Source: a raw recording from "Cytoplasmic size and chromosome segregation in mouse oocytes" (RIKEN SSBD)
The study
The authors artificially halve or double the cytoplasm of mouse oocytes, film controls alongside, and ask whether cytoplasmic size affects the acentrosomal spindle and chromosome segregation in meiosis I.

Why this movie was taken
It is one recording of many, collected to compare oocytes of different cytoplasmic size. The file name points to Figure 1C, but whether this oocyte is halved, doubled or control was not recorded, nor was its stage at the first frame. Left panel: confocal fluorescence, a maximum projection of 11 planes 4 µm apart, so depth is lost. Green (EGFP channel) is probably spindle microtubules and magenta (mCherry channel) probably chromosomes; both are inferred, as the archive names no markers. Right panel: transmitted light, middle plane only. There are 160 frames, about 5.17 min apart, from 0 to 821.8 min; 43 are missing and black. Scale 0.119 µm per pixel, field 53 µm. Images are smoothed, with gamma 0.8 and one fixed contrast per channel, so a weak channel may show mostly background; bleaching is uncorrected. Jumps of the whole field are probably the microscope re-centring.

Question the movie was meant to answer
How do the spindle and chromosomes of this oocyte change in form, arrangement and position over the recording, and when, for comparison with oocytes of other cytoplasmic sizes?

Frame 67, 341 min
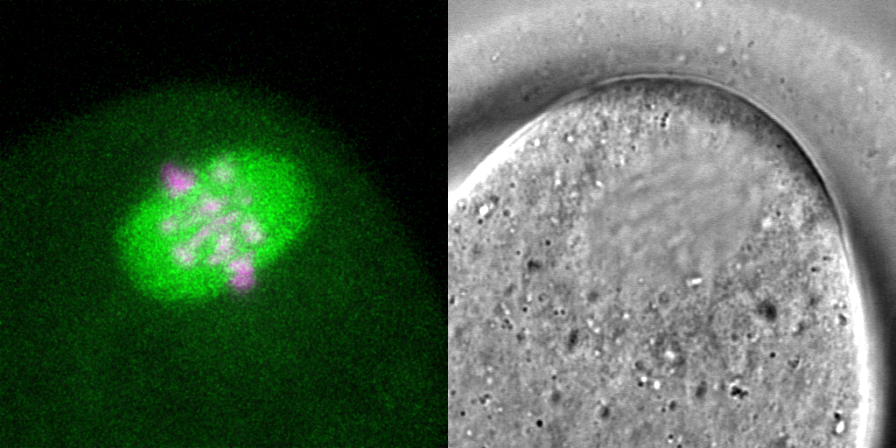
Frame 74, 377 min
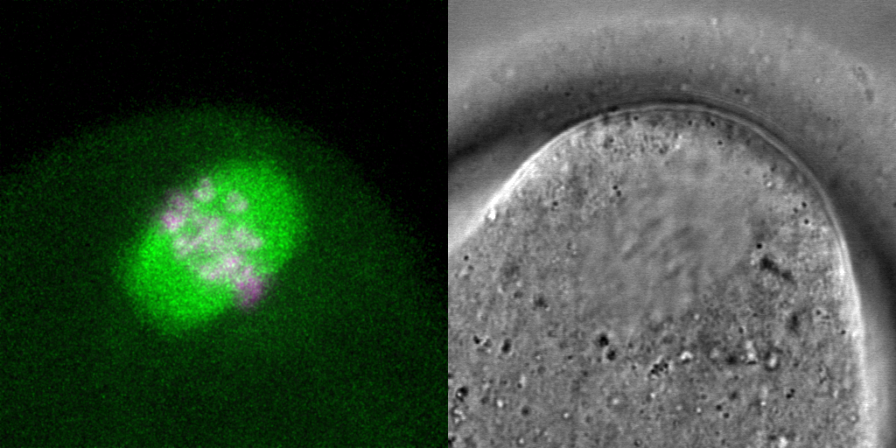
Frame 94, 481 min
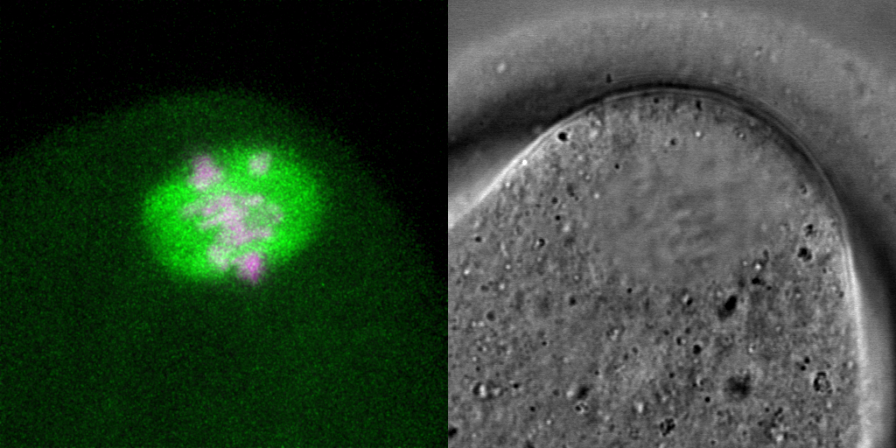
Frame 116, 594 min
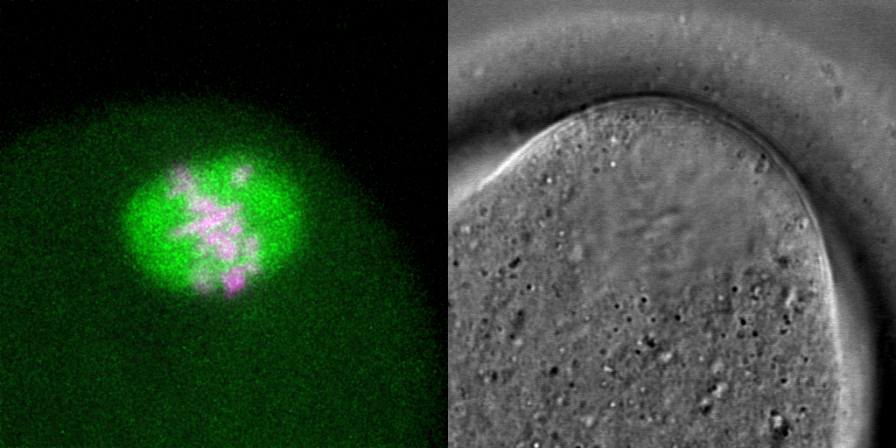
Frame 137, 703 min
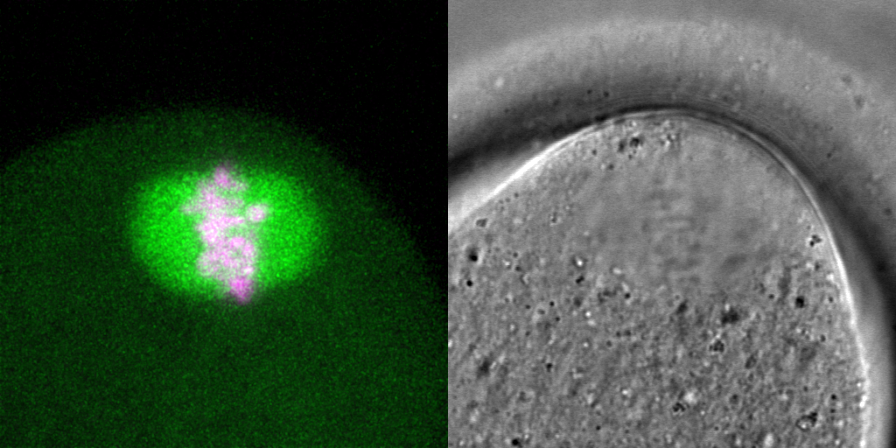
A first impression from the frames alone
One small chromosome body stays off the plate in the same half-spindle for about eight hours. Seen: a compact body, smaller than most of its neighbours, lies beside the plate on the cortex-facing side at 326-341 min and in nearly every sampled frame from 398 to 822 min, usually 2-5 µm from the midline. It keeps its place relative to the plate while the spindle rocks and turns, and the plate tightens and loosens without it. Known: a bivalent under balanced pull should reach the equator, and a mono-oriented one usually drifts toward a pole. This body does neither. Inference: it may be a bivalent with a stable but uneven (partly merotelic) attachment, or a univalent. Tracking gaps before 388 min mean the early body may be a different chromosome. It is also a candidate for the source of the missing anaphase.

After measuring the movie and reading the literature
One chromosome seems off the plate for hours
In one mouse egg that did not divide during filming, one chromosome body appeared to one side of the lined-up chromosomes in all 66 usable images over seven hours, but flattened images cannot tell a misplaced chromosome from a tilted plate.

The test this claim most needs, depth, cannot be run: the movie is a projection of planes 4 um apart, and tilt could produce much or all of the effect. The offset grows as the spindle shortens in projection (rho -0.60) and as the plate looks broader (0.58). A rigid-tilt fit leaves 2.9 um from the plate line at zero tilt if the spindle is 24.3 um long, but only 0.6 um, not distinguishable from zero, if it is 26 um. It was longer than that earlier. 

What is seen. In one oocyte that reaches 822 min without anaphase, one compact chromosome body lies on the plate's flank in the half-spindle nearer the cortex. It was followed in 66 of 66 readable frames from 377 to 822 min, with three frames re-seeded by hand. My first tracker was restricted to that side. Without the restriction, forward and backward tracks agree in 66 of 66 frames at a loose step limit and 49 of 66 at a tighter one; the tightest fails. The body is isolated in 48 of 66 frames, nearly always from about 480 to 700 min, but in only 6 of 15 at the end, where it sits on the plate's edge. 

What counts against it. Persistence is not special: a mirrored seed also found 63 peaks, though 22 were isolated against 39, and other tracks in this movie last 362-507 min. The body is not small; its signal is no lower than other isolated bodies. Before 377 min two bodies occupy this flank, so eight hours becomes seven and a half. 

Explanation. I slightly favour a whole bivalent not under balanced bipolar pull, toward the outer spindle (42%), over tilt alone (38%). In 17 frames with the tightest plate it remains 3.7 um from the plate line, but 2.5 um from the spindle centre. Attachment and cause are untested. The nearest paper opened, PMC12457643, finds merotelic attachments preferentially in the outer region. What is new is only the duration of one body in one oocyte. 

Other movies. 0 of 3 show an equally long isolated case, but they divide, which shortens the window; bodies off the plate for 93-175 min appear in all three. One of three entered anaphase with a body still off the plate, and published work says few misaligned bivalents do not delay meiosis I. The body should not be called the cause of the missing anaphase. 

The source abstract concerns biorientation efficiency and misaligned chromosomes; the paper itself could not be read. Original z-stacks would settle the question.

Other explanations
1. Tilted or bowed plate: an ordinary bivalent on the near or far rim, displaced by projection, about 38%. For: correlations; tilt fit with a 26 um spindle needs about 6 um depth, which a plate of about 7 um radius allows (inference); a blurred body on the opposite lower-left flank at frames 95-113 and 129-135. Against: tight-plate frames above; signal beyond it at its own height is only 0.5-4%. 
2. Different chromosomes in turn after frame 74: about 10%. For: black frames, and a 10 px limit loses it or switches body. Against: 66/66 two-way agreement at 20 px and no second peak within 1.9 um. Open before frame 74. 
3. Univalent: about 8%. Signal is not half of other isolated bodies, but projection and 8-bit gamma weaken this. 
4. Noise or display artefact: about 2%. Visible in single frames and moves with the spindle. 
As the source of the missing anaphase: not supported. 1 of 3 other oocytes divided with a body off the plate; a few misaligned bivalents are reported not to delay meiosis I. DNA damage or imaging arrest is untested.

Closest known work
Nearest: PMC12457643 (opened; same laboratory). Unstretched chromosomes and merotelic attachments in the outer spindle of Kif11-haploinsufficient mouse oocytes, with delayed or blocked anaphase. Same: peripheral unstretched chromosome, no anaphase. Differs: genetic change, many chromosomes, attachments stained. Left as new: only the duration of one tracked body, in one oocyte, if its offset is real. 
PMC7125192 (opened): one or more chromosomes off the plate before anaphase I in 15-21% of controls and 48-61% of extra-soft oocytes; they still divide. Not tracked for hours. 
PMC3898714 (opened): rare misaligned bivalents do not affect meiosis I; Mlh1-/- univalents move from end to end of the spindle, unlike this body. 
PMC3220673 (opened): a single bivalent alone in a half-oocyte supports the checkpoint. 
PMC5665484 (opened): meiosis I arrest after DNA damage without obvious morphological change. 
PMC6680117 (abstract only): merotelic attachments common in meiosis II.

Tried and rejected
Removing tilt by regression: inconclusive, depends on unknown spindle length. Univalent by half signal: not supported. Continuity at 326-372 min: ambiguous. Persistence alone as evidence: rejected, since a mirrored seed also gets 63 hits and other tracks in this movie last 362-507 min. My earlier 'never crosses the midline': weakened, because the first tracker was restricted to one side; rechecked without the restriction. Link to missing anaphase: no supporting evidence. Two last searches were refused for quota. Halved, control or doubled: not attempted.

